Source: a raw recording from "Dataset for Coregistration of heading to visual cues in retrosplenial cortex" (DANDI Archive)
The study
The authors use two-photon calcium imaging in awake, head-fixed mice inside an air-floated circular chamber with visual cues on its wall, and ask how retrosplenial cortex aligns the sense of heading with visual landmarks. A motor turns the chamber and the mouse walks along with the floor, so its heading relative to the cues changed while its head stayed still.

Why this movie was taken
It is one of many recordings of local neurons or of incoming axons (from anterodorsal thalamus or higher visual areas), made to compare their activity across headings. Here, in female mouse SKKS103 (Slc17a7-Cre, AAV-flex-GCaMP7b in AM/PM), axons and boutons from higher visual areas AM/PM carry GCaMP7b, which brightens when an axon is active. Identical cues were on opposite walls; whether the lights were on is not recorded. One grayscale panel, 1.09 µm per pixel. The clip is an excerpt: 180 frames over 53.7 s, about 0.3 s apart, each averaging 3 raw frames, binned 2x2, lightly smoothed, fixed contrast, no motion or bleaching correction. Chamber still 0.0 to 3.8 s, then turning at about 20 degrees/s to the end; full turns completed at 22.2 and 40.2 s. Orientation may be rotated or mirrored.

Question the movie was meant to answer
Does axon fluorescence change when the chamber turns, and does any change depend on heading relative to the cues?

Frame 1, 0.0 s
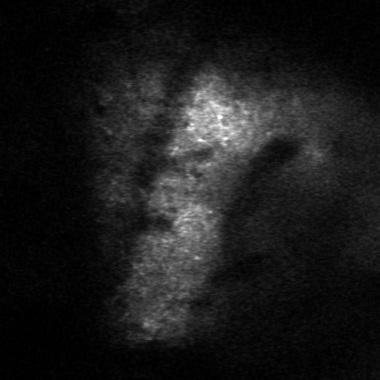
Excitatory neurons in the higher visual areas AM and PM send axons into retrosplenial cortex, and this field shows their terminal arbors rather than the local retrosplenial cells. Each spike travelling down an axon opens voltage-gated calcium channels in its boutons. The calcium triggers glutamate release and also brightens GCaMP7b, so fluorescence reports the visual signal being delivered, slowed and smoothed by the indicator. Retrosplenial neurons are thought to combine such input with head-direction signals, including those from anterodorsal thalamus, to anchor heading to landmarks.

The experiment asks whether rotation itself drives these axons or whether they respond at particular headings. Because identical cues face each other, an axon driven by a cue could respond twice per turn, about 9 s apart at this speed, provided the lights are on.

The chamber is still now, so this is the stationary reference. Labelled axons form a dense, patchy felt, with the brightest patch holding a few compact points that are probably boutons or small clusters of them. Broad dark bands cutting through it are probably shadows of overlying blood vessels. A single frame cannot separate active axons from those with more indicator, denser arbors or better focus, since GCaMP7b is fairly bright even at rest.

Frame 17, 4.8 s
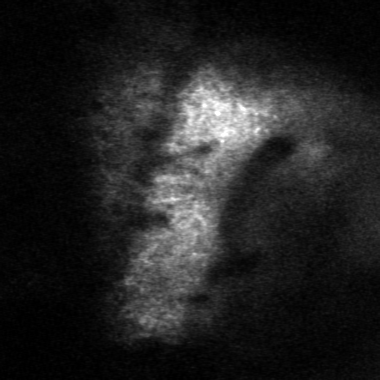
Many AM/PM axons probably became more active together as the chamber started to turn. While it was still, GCaMP7b did not hold level: patch and strip dimmed by about 15% over the first 3 s with the tissue almost motionless sideways, so the axons were probably quietening and clearing calcium, though slow depth drift is possible. The dimming had begun to reverse by 3.6 to 3.9 s, at or just before the recorded start of turning, which could be arousal or a small timing offset. By 4.8 s GCaMP7b is about 50% above its 3.0 s level in patch and strip, and short axon segments stand out that were faint before.

If the lights are on, the cues sweeping past could drive these visual axons. Walking, arousal or the motor's sound and vibration could too. The tissue also shifted by about 4 µm from 4.5 s, so depth contributes, especially on the patch's vessel-side flank, which gains most. However, the other AM/PM recordings examined also brighten within about 1 s of the turn, including one whose tissue moved only about 1 µm sideways, which favours shared firing. The chamber has turned only about 20 degrees, so rotation onset and heading cannot yet be separated.

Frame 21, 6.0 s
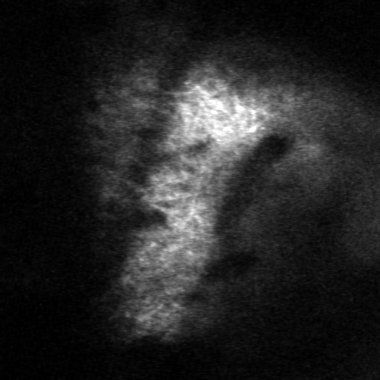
The AM/PM axons probably stay well above their stationary level as the turn reaches about 40 degrees, and GCaMP7b climbs a little further, by about 5% in the densest patch and 9% in the strip since 4.8 s, as expected if spikes keep refilling boutons with calcium faster than they clear it. The patch's vessel-side flank gains most, about 17%, and the whole arbor shifts sideways by several micrometres over the same time, so part of that gain is probably depth movement.

The finer changes probably owe more to brain movement than to new firing. The compact points that persisted through the stationary period blur into a mesh of thin axon segments, while the whole arbor and the vessel shadows shift sideways and back. One straight axon in the strip appears at 5.1 s, fades, returns at 5.7 s and fades again, probably too quickly for GCaMP7b alone. Walking or the motor's movement could be carrying different axons through the focal plane, so individual segments that come and go are weak evidence of firing. Heading tuning still needs repeated passes.

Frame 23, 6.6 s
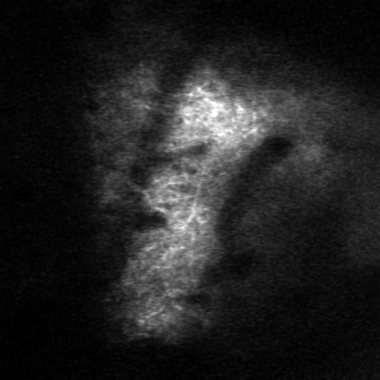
The AM/PM axons probably begin to lose some of their onset response as the chamber passes about 50 degrees. GCaMP7b dims modestly through the densest patch and its flank beyond the vessel shadow, while the lower strip changes less. If firing slowed, boutons would pump out calcium faster than spikes refill it, and the indicator would then fade over several hundred milliseconds. Adaptation after the start of motion, or a cue leaving these neurons' receptive fields, could each cause this.

Focus offers a competing explanation, because at 6.6 s the tissue sharpens: compact points return within the densest patch, and the straight axon in the strip reappears at 6.3 s and is clearer and longer by 6.6 s. Its third appearance in the same place, while the patch around the points dims, fits the brain settling back toward an earlier depth better than a burst in that one axon. The dimming is therefore only weak evidence of reduced firing.

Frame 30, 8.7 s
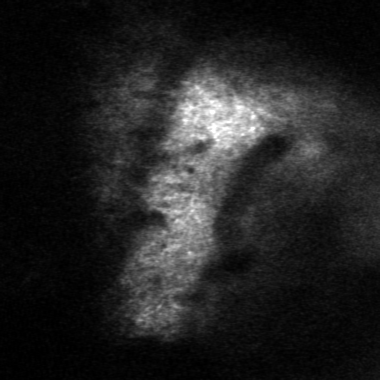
The AM/PM axons probably keep firing above rest through the first quarter turn, but their response eases while the brain moves in depth. From 6.6 to 7.8 s the same axon mesh stays in view, including the straight axon in the strip, and yet GCaMP7b keeps slipping: by 8.1 s patch and strip are 11 to 15% below their 6.0 s level. Fading in a largely unchanged mesh fits adaptation after motion onset, though slow depth drift could add to it.

The mesh then softens, and by 8.7 s a different set of structures is sharp: the straight axon is gone, an oblique axon appears at the flank of the densest patch, and small dark holes stand out, probably unlabelled local somata or small vessels. Calcium cannot reveal such holes, so the brain has probably moved in depth, perhaps with the mouse's gait or posture. Depth shifts of a few micrometres are known to brighten or dim boutons on their own (PMC7318612).

GCaMP7b rises by about 14% in the patch and 27% on its vessel-side flank from 8.1 to 8.7 s, but only 4% in the strip. A cue entering receptive fields near 95 degrees could do this, but the tissue shifts by about 3 µm in the same frames, so denser arbors at the new depth explain it more simply.

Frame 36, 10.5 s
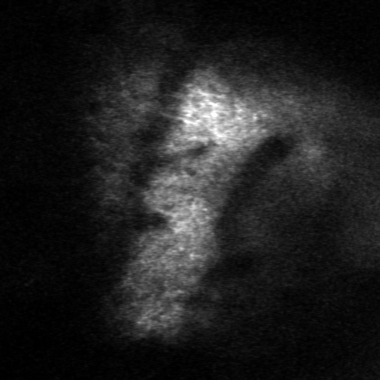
The AM/PM axons probably hold their raised activity from about 95 to 115 degrees, then perhaps ease by 130. GCaMP7b stays bright in the densest patch through 9.9 s, so the rise at 8.7 s was not a brief flash. By 10.5 s the vessel-side flank has lost about a quarter of its 9.9 s brightness and the patch about a tenth, while the strip, which did not share those peaks, has drifted down by about 8% since 8.7 s. The strip's slow, smooth decline fits a gradual easing of firing after motion onset. The steeper loss on the flank could mean that one group of axons is firing less as a cue leaves its receptive fields.

The brain is still moving in depth, though. The small dark holes blur at 9.0 s, sharpen again by 9.6 to 9.9 s, then smear by 10.5 s, when thin axons come into view at the patch's edge and reach into the neighbouring vessel shadow. Those axons are probably newly in focus, and the flank's dimming may share that cause, since the tissue slides back by about 3 µm as it happens. The oblique axon of 8.7 s is lost within 0.3 s, probably too fast for calcium clearance and GCaMP7b decay alone. Only a repeat at the same heading could support tuning.

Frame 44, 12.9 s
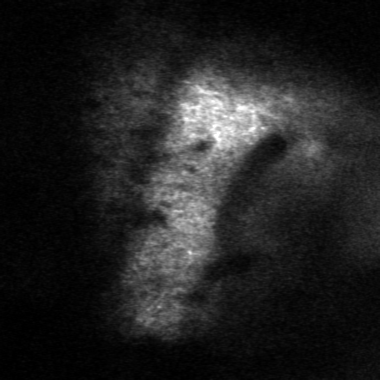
The AM/PM axons probably stay active to nearly half a turn, and those at the vessel-side flank of the densest patch recover the brightness they had lost by 10.5 s. GCaMP7b there rises in steps, from about 11.4 s to a maximum at 12.9 s, when curved axon segments stand out, while the lower strip barely changes. A subset of axons could be firing more as the view changes, since this rise over a second or more is compatible with calcium building up in boutons.

The flank, however, tends to be bright when the small dark holes are sharp, as at 8.7 s and now, and dim when they smear, as at 10.5 s. That pairing favours depth movement over a cue leaving and entering receptive fields. Also, the thin axons crossing into the vessel shadow fade as the holes sharpen.

Because the opposite walls match, the mouse now faces roughly its starting view. A visually driven rise near 95 degrees should recur at about 18 s.

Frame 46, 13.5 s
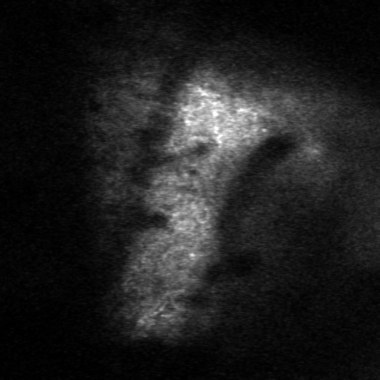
The AM/PM axons probably do not change their firing much as the chamber passes half a turn at about 13.0 s. The brain moves in depth again instead. GCaMP7b falls modestly along the vessel-side flank of the densest patch by 13.5 s, after holding fairly well at 13.2 s. Over the same 0.6 s the vessel shadow loses its crisp, rounded end, one small dark hole in the strip disappears, and another merges into an oblique dark band, probably a small vessel or its shadow. None of these changes can come from calcium.

A straight axon sharpens low in the strip, probably the one seen at 5.1 to 7.8 s, so the tissue may be returning to that earlier plane. The compact point higher in the strip persists, as expected of a bouton with high resting fluorescence. The flank dims as the holes blur, repeating the earlier pairing and weakening the case that its peak at 12.9 s was a response to heading. Slower firing could still contribute.

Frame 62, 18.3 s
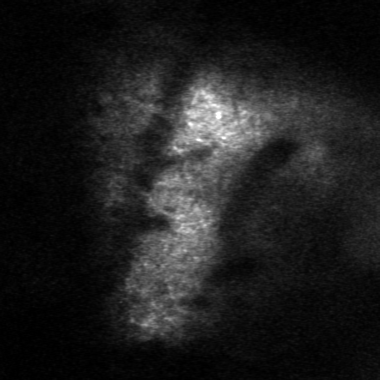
The AM/PM axons give little support for the visual response predicted for about 18 s. Near 270 degrees the matching walls should repeat the 95-degree view. GCaMP7b does flash on the vessel-side flank at 17.7 s, by about 18%, but for one frame only: the axons blur, the holes below the patch turn round, the strip hardly brightens, and the flash is gone 0.3 s later. That is probably depth movement, because firing would leave calcium and GCaMP7b fluorescence that take longer to clear.

A slower rise came earlier. From 14.4 to 15.6 s the flank gains about 28%, the patch 12% and the strip 8%, then all ease. The tissue shifts by about 3 µm as this happens, so movement probably inflates the flank, but the strip's share leaves room for a shared increase in firing, perhaps with walking.

Depth changed again by 18.3 s. The straight axon low in the strip persists through 15.9 s and is lost by 16.8 s, and the strip's compact point also goes, while a point at the centre of the densest patch becomes larger and crisper and others sharpen along the patch's lower edge. The tissue has also slid back close to its stationary position, yet the strip remains about a quarter brighter than then, so these axons are probably still firing above rest.

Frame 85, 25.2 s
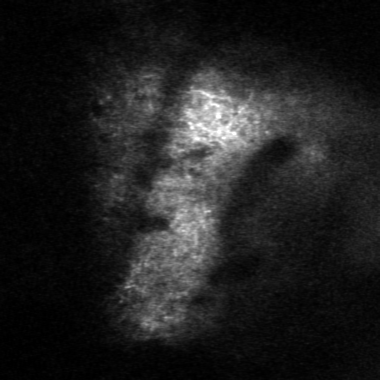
AM/PM axons within the densest patch probably increase their firing as the second turn begins, although a change of depth helps reveal them. Through 22.8 s the patch shows no sustained rise, only short swings. Branching axons then emerge in it by 24.0 to 24.6 s, when the patch gains about 6% and the strip stays level, so a local group of axons may be firing more or coming into focus. By 25.2 s the brightening has become general: GCaMP7b is up about 12% in the patch, 10% in the strip and 7% beyond the vessel shadow since 24.0 s. A rise shared this widely fits arousal or walking, and the tissue shifts by about 1.5 µm with it. The patch's central point stays in place throughout, so the plane has not shifted completely, although small dark holes sharpen.

Earlier, short axons at the strip's lower edge and across the vessel shadow stand out together at 20.7 s and are still visible, mostly fainter, at 21.6 s. That could be a brief shared burst or a tilt of the tissue.

The heading is now about 60 degrees. A similar shared rise came near the matching view at about 15.6 s, but on the first turn GCaMP7b was falling at this heading, and another 9% rise in the strip peaked near the starting heading at 22.2 s. Heading tuning is therefore not established.

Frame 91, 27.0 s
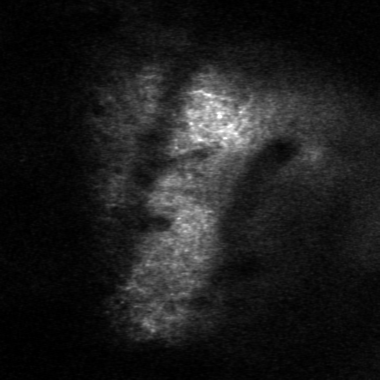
The AM/PM axons probably fire less as the chamber turns from about 60 to 95 degrees, and they give no sign of the brightening seen near this heading on the first turn. GCaMP7b declines steadily from 25.2 to 27.0 s, by 11 to 14% in the densest patch, its vessel-side flank, the strip and the sparse arbor beyond the vessel shadow alike. The axon along the patch's upper edge and the central point remain visible and the tissue shifts by only about 1 µm, so axons are mostly fading in place, as expected if boutons across the arbor clear calcium together. A shared decline like this suits a change of arousal or walking better than a cue leaving particular receptive fields.

Depth still contributes: the small dark hole below the patch blurs while the oblique dark band lengthens, and compact points sharpen in the strip beside the vessel notch.

At 8.7 s the patch and flank brightened at this same heading with the holes sharp; now both dim as a hole blurs. With only a one-frame flash at 17.7 s, that earlier rise was more likely depth movement than cue tuning, though different axons may be in focus.

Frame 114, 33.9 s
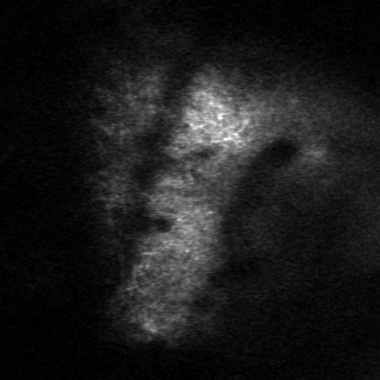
The AM/PM axons show no rise at the view matching the one where the densest patch brightened in the second turn; instead their activity probably sinks close to its stationary level. That brightening spanned about 35 to 60 degrees, so a cue response shared by the facing walls should return from about 33 s. GCaMP7b first swings up by 6 to 10% at about 27.9, 29.4 and 32 s, in patch and strip together and at unrelated headings, which suits brief changes of gait or arousal. It then falls from 32.7 to 33.9 s, by 11% in the patch, 13% on its flank and 9% in the strip, to the lowest level since the turn began. The patch is now about as bright as at 0.0 s. The 25.2 s rise is therefore less likely to be cue tuning, although different axons may now be in focus.

Depth movement probably explains which axons stand out. The patch's central point persists throughout, but the axon along its upper edge is lost by 33.9 s, and a curved axon on its flank is clearest at 31.5 to 32.7 s. Across the vessel shadow, sparse thin axons are clearer from about 29.4 s, while the small dark hole below the patch repeatedly changes shape. The fine pattern otherwise changes little as the arbor dims, so reduced firing probably contributes.

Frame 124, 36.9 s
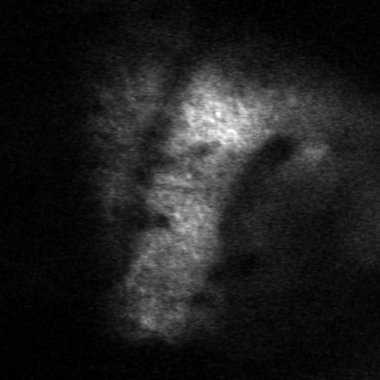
The AM/PM axons probably keep their firing fairly steady at the low level reached by 33.9 s, from about 235 to 280 degrees, and then the brain moves in depth within 0.6 s. Patch and strip are then only slightly above their average while the chamber was still, although it is turning at the same speed, so rotation alone does not hold these axons at their onset level. Through 36.3 s the densest patch keeps its central point and the pair of short axon segments at its lower edge. Another oblique axon shows clearly near the central point only at 35.4 s, probably as it passes through focus.

By 36.9 s GCaMP7b is brighter and smoother across the patch and its vessel-side flank, while the short segments, the fine axons in the strip and those across the vessel shadow fade. The vessel shadow narrows and the dark hole below the patch becomes more compact, which calcium cannot cause. A plane with denser, less resolved arbors is the simplest explanation, although the strip also brightens by about 7%, so shared firing could add to it.

The heading, near 295 degrees, roughly matches the view at 8.7 to 9.9 s, but that brightening also accompanied a depth change, so the resemblance is weak evidence for tuning.

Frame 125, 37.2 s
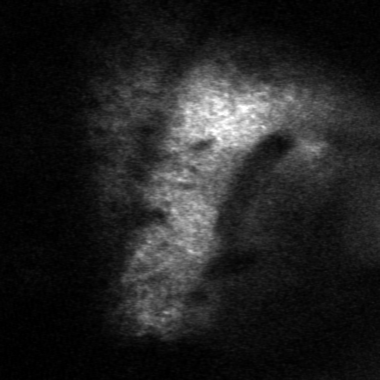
The brain continues its depth movement, carrying a different set of AM/PM axons into focus within 0.3 s, and this gives little sign of what those axons are signalling. The densest patch's central point, a landmark through my recent notes, is no longer distinct, too abrupt a loss for GCaMP7b decay in a bouton with high resting fluorescence. Meanwhile the dark hole below the patch sharpens into an oblique slit, the rounded end of the vessel shadow shifts and becomes crisper, and an oblique axon emerges low in the strip.

GCaMP7b brightens further along the vessel-side flank, where new compact points and short axon segments stand out. Bright flank and sharp holes again occur together, so denser arbors at this plane probably explain most of the rise. A shared burst of firing could add to it, since calcium can brighten GCaMP7b this quickly. At about 300 degrees, tuning remains unsupported.

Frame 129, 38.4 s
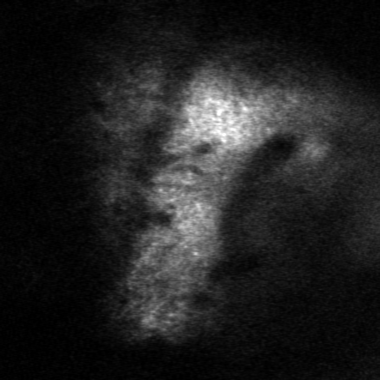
The AM/PM axons along the vessel-side flank lose part of the brightness they gained at about 37 s, and most of the loss is probably the brain settling back. GCaMP7b there drops by about 12% between 37.5 and 37.8 s, as the tissue slides back by nearly 2 µm, and then by only another 3 to 4% to 38.4 s. The core of the densest patch falls by about 6% overall. Calcium clearance and indicator decay could account for the slower part. The small dark holes remain distinct throughout, so bright flank and sharp holes do not always go together; the flank follows the sideways displacement more closely.

Depth still changes. The oblique slit below the patch becomes rounder, the vessel shadow's edge softens, and the oblique axon low in the strip is lost. Compact points stand out again in the patch centre and the strip, probably resting-bright boutons back in focus.

The strip remains well above its level at 36 s although the tissue is settling back, so a shared increase in firing may have accompanied the movement. The heading is now near 325 degrees. At matching views the flank dimmed around 10.5 s and again, by about 14%, from 19.2 to 20.4 s, but brightened near 29.4 s, so tuning remains unsupported.

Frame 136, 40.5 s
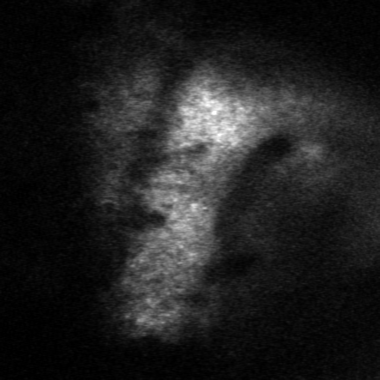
The AM/PM axons along the vessel-side flank probably continue to quieten as the second turn ends and the starting view returns, while those in the core of the densest patch stay active. GCaMP7b on the flank fades a little further by 40.5 s, while the lower strip holds its level. The fading began at about 37.5 s, so indicator decay alone would probably not last this long; firing would have to ease gradually, or the plane drift.

The plane does keep changing. The dark hole below the patch smears at 39.0 to 39.6 s, becomes compact by 40.2 s and smears again by 40.5 s. Yet the flank does not recover when the hole is compact, which leaves some room for reduced firing. The strip's compact point fades while others emerge beside the vessel notch. The patch's central point is distinct again, supporting its earlier loss as defocus.

No clear rise accompanies the return to the starting heading, so cue tuning remains unsupported.

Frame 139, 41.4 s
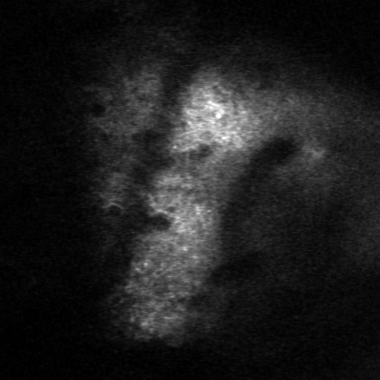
The brain settles into a sharper plane as the third turn begins, and GCaMP7b falls across the AM/PM arbor as it does so: by about 12% on the vessel-side flank, 11% in the patch core and 7% in the strip from 40.5 to 41.4 s. The tissue slides by about 4 µm over the same time, returning close to where it was before the 37 s movement, so depth probably explains much of the fall, and slower firing could add to it. The strip remains brighter than at 36 s, so the axons probably have not dropped back to that low level.

From 41.1 s the patch's central point becomes larger and crisper, and by 41.4 s a short axon segment stands out beside it. A curved axon across the vessel shadow, only faintly visible at 40.5 s, becomes a distinct line. The vessel notch and the small dark hole above it sharpen at the same time, which calcium cannot explain.

Sharp points with a dimmer surround also occurred at 6.6 and 18.3 s, favouring focus over reduced firing as the main cause. A burst in the segment beside the central point remains possible, since GCaMP7b can rise this fast. The heading is only about 25 degrees, before the 35 to 60 degree range where the patch brightened on the second turn.

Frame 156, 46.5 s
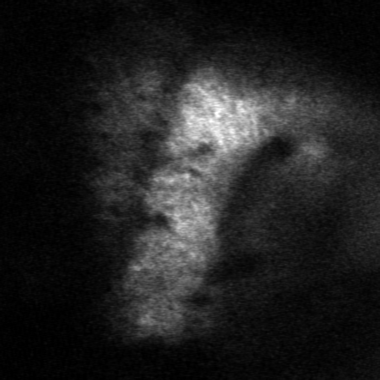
The AM/PM axons brighten again as the chamber passes 35 to 60 degrees, but not in a way that singles out that heading. From 42.0 to 43.2 s GCaMP7b rises by about 10% in the densest patch, its flank, the strip and beyond the vessel shadow, about as much as at 25.2 s, and falls back by 44.4 s. A similar shared rise follows by 45.6 s, near 105 degrees, and none came at the matching view near 33 s. The tissue shifts by about 2 µm with each rise, so brief bouts of gait or arousal that move the brain, and may also drive shared firing, fit better than a cue at one heading.

The vessel-side flank behaves differently. It peaks at 45.0 s, eases by 45.9 s and gains 18% by 46.5 s, near 125 degrees, while the strip does not rise at all. The central point and the axon by the notch fade as the patch becomes smoother, while the dark hole below it becomes compact and another opens in the strip. As at 36.9 s, movement to a plane of denser arbors probably explains most of this. The flank was fading near this heading at 10.2 to 10.5 s, so a consistent heading response is unlikely.

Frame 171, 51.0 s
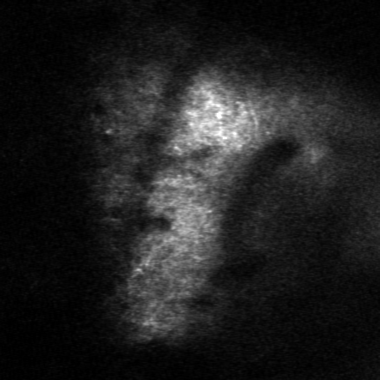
The AM/PM axons probably keep a fairly steady level of firing from about 125 to 215 degrees, once the brain leaves the plane that made the flank bright. GCaMP7b on the vessel-side flank peaks at 46.8 s and drops by 47.4 s as the smooth patch turns granular and the dark hole below it smears. The patch's central point is distinct again by 48.0 s and persists, so the brightening at 46.5 to 46.8 s looks more like defocus into denser arbors than a sustained burst. A smaller flank rise at 48.9 s, about 11% for one frame, also comes with a sideways jump of about 2.5 µm.

A curved axon along the flank stands out from 48.6 s, near half a turn. Curved axons there were also clear near this heading at 12.9 and 31.5 s, so this is a candidate for tuning if it is the same axon. However, it is already faintly visible at 46.5 s, weakens at 50.4 s and is crisp by 51.0 s as an oblique axon low in the strip also sharpens. That favours focus, and no matching appearance was noted near the starting view.

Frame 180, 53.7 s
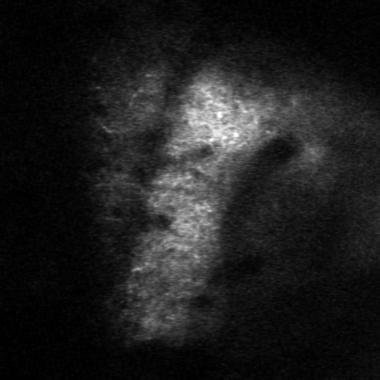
The AM/PM axons probably hold a fairly steady overall level of firing in the densest patch from about 215 to 270 degrees, while the strip eases by about 8% and small depth movements keep changing which axons are in focus. The patch's central point persists. The curved flank axon fades by 51.9 to 52.2 s, is visible again by 52.8 s and softens by 53.7 s. Such a quick loss and return weakens it as a candidate for heading tuning. Thin axons beyond the vessel shadow sharpen as the oblique axon low in the strip shortens, and the dark hole below the patch alternates between smeared and compact, again favouring focus.

The view now matches that near 90 degrees. The flank gains about 10% from 52.2 to 53.1 s as the strip fades, but it was dim at this view at 26.7 s and only flashed at 17.7 s. Across this excerpt, the arbor gives a probable response to rotation onset and no consistent heading response. The onset rise is confounded by movement, but patch and strip stay on average 15 to 20% above their stationary level even when the tissue returns close to its stationary position. Individual boutons could still be tuned, but showing that would require depth correction and more turns.

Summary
AM/PM neurons send visual signals along axons into retrosplenial cortex. Spikes let calcium into their boutons, triggering glutamate release and brightening GCaMP7b. Retrosplenial neurons are thought to combine this input with head-direction signals to anchor heading to landmarks.

While the chamber was still (0.0 to 3.8 s), the arbor dimmed by about 15% over 3 s, then began to recover. By 4.8 s, about 1 s after turning began, patch and strip were about 50% above their 3.0 s level, and brightness peaked near 6.0 s. It then declined unevenly, and by 34 to 36 s patch and strip were only slightly above their stationary average, before jumping again at about 37 s. The vessel-side flank peaked near 6.0, 8.7, 9.9, 12.9, 15.6, 37 and 46.8 s, closely following sideways displacement of the tissue (up to about 6 µm). Smaller rises of roughly 10%, shared by patch and strip, came every few seconds at many headings.

Many changes came with altered vessel shadows and dark holes, or swapped axons within 0.3 s. The brain was therefore moving in depth, probably as the mouse walked, and depth shifts of a few micrometres can brighten or dim boutons by themselves (PMC7318612).

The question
Rotation: probably yes. The onset rise came with a tissue shift, but when the tissue later lay near its stationary position, patch and strip were still on average 15 to 20% brighter than when still. The five other recordings examined help: all four of AM/PM axons brightened within about 1 s of the turn, including one whose tissue moved only about 1 µm sideways, whereas the one of thalamic axons barely rose. Vision, walking and arousal cannot be separated here, and the chamber never stops again.

Heading: no consistent response across the arbor. The brightening near 95 degrees (8.7 s) was followed at matching views by a one-frame flash (17.7 s), no rise (26.7 s) and rises that came with tissue shifts (near 36.9 and 45 s). The rise at 35 to 60 degrees (25.2 s) recurred at 43.2 s and roughly at 15.6 s, but not at 33 s, and similar rises came at other headings. Local patterns did not repeat clearly every half turn, whereas the same analysis found such repeats in two AM/PM recordings from another mouse and, more weakly, in a second recording from this one. Depth movement could be hiding tuned boutons here.

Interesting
1. The densest patch's central point is visible at 0.0 s and 53.7 s in nearly the same place, despite temporary losses. It could be a large bouton or bouton cluster with high resting calcium or much indicator. Its persistence is clear; its identity is a guess. Motion-corrected volumes with a calcium-independent label, then electron microscopy, could test this.

2. AM/PM axons look dense in the patch and strip but sparse beyond the vessel shadow, where single thin axons stand out at 53.7 s. Their input could be clustered onto particular retrosplenial domains. I am unsure, because vessel shadows, uneven labelling and depth could mimic this. Cleared-tissue tracing from several AM/PM injections would help.

3. Before the turn, the arbor dimmed for 3 s and then began to brighten at about 3.3 to 3.9 s, with almost no sideways movement. Axon activity could be following arousal that changes before the chamber moves. My confidence is low because a small timing offset or slow depth drift could mimic it. Pupil and walking records around many starts and stops, in light and darkness, could separate these causes.

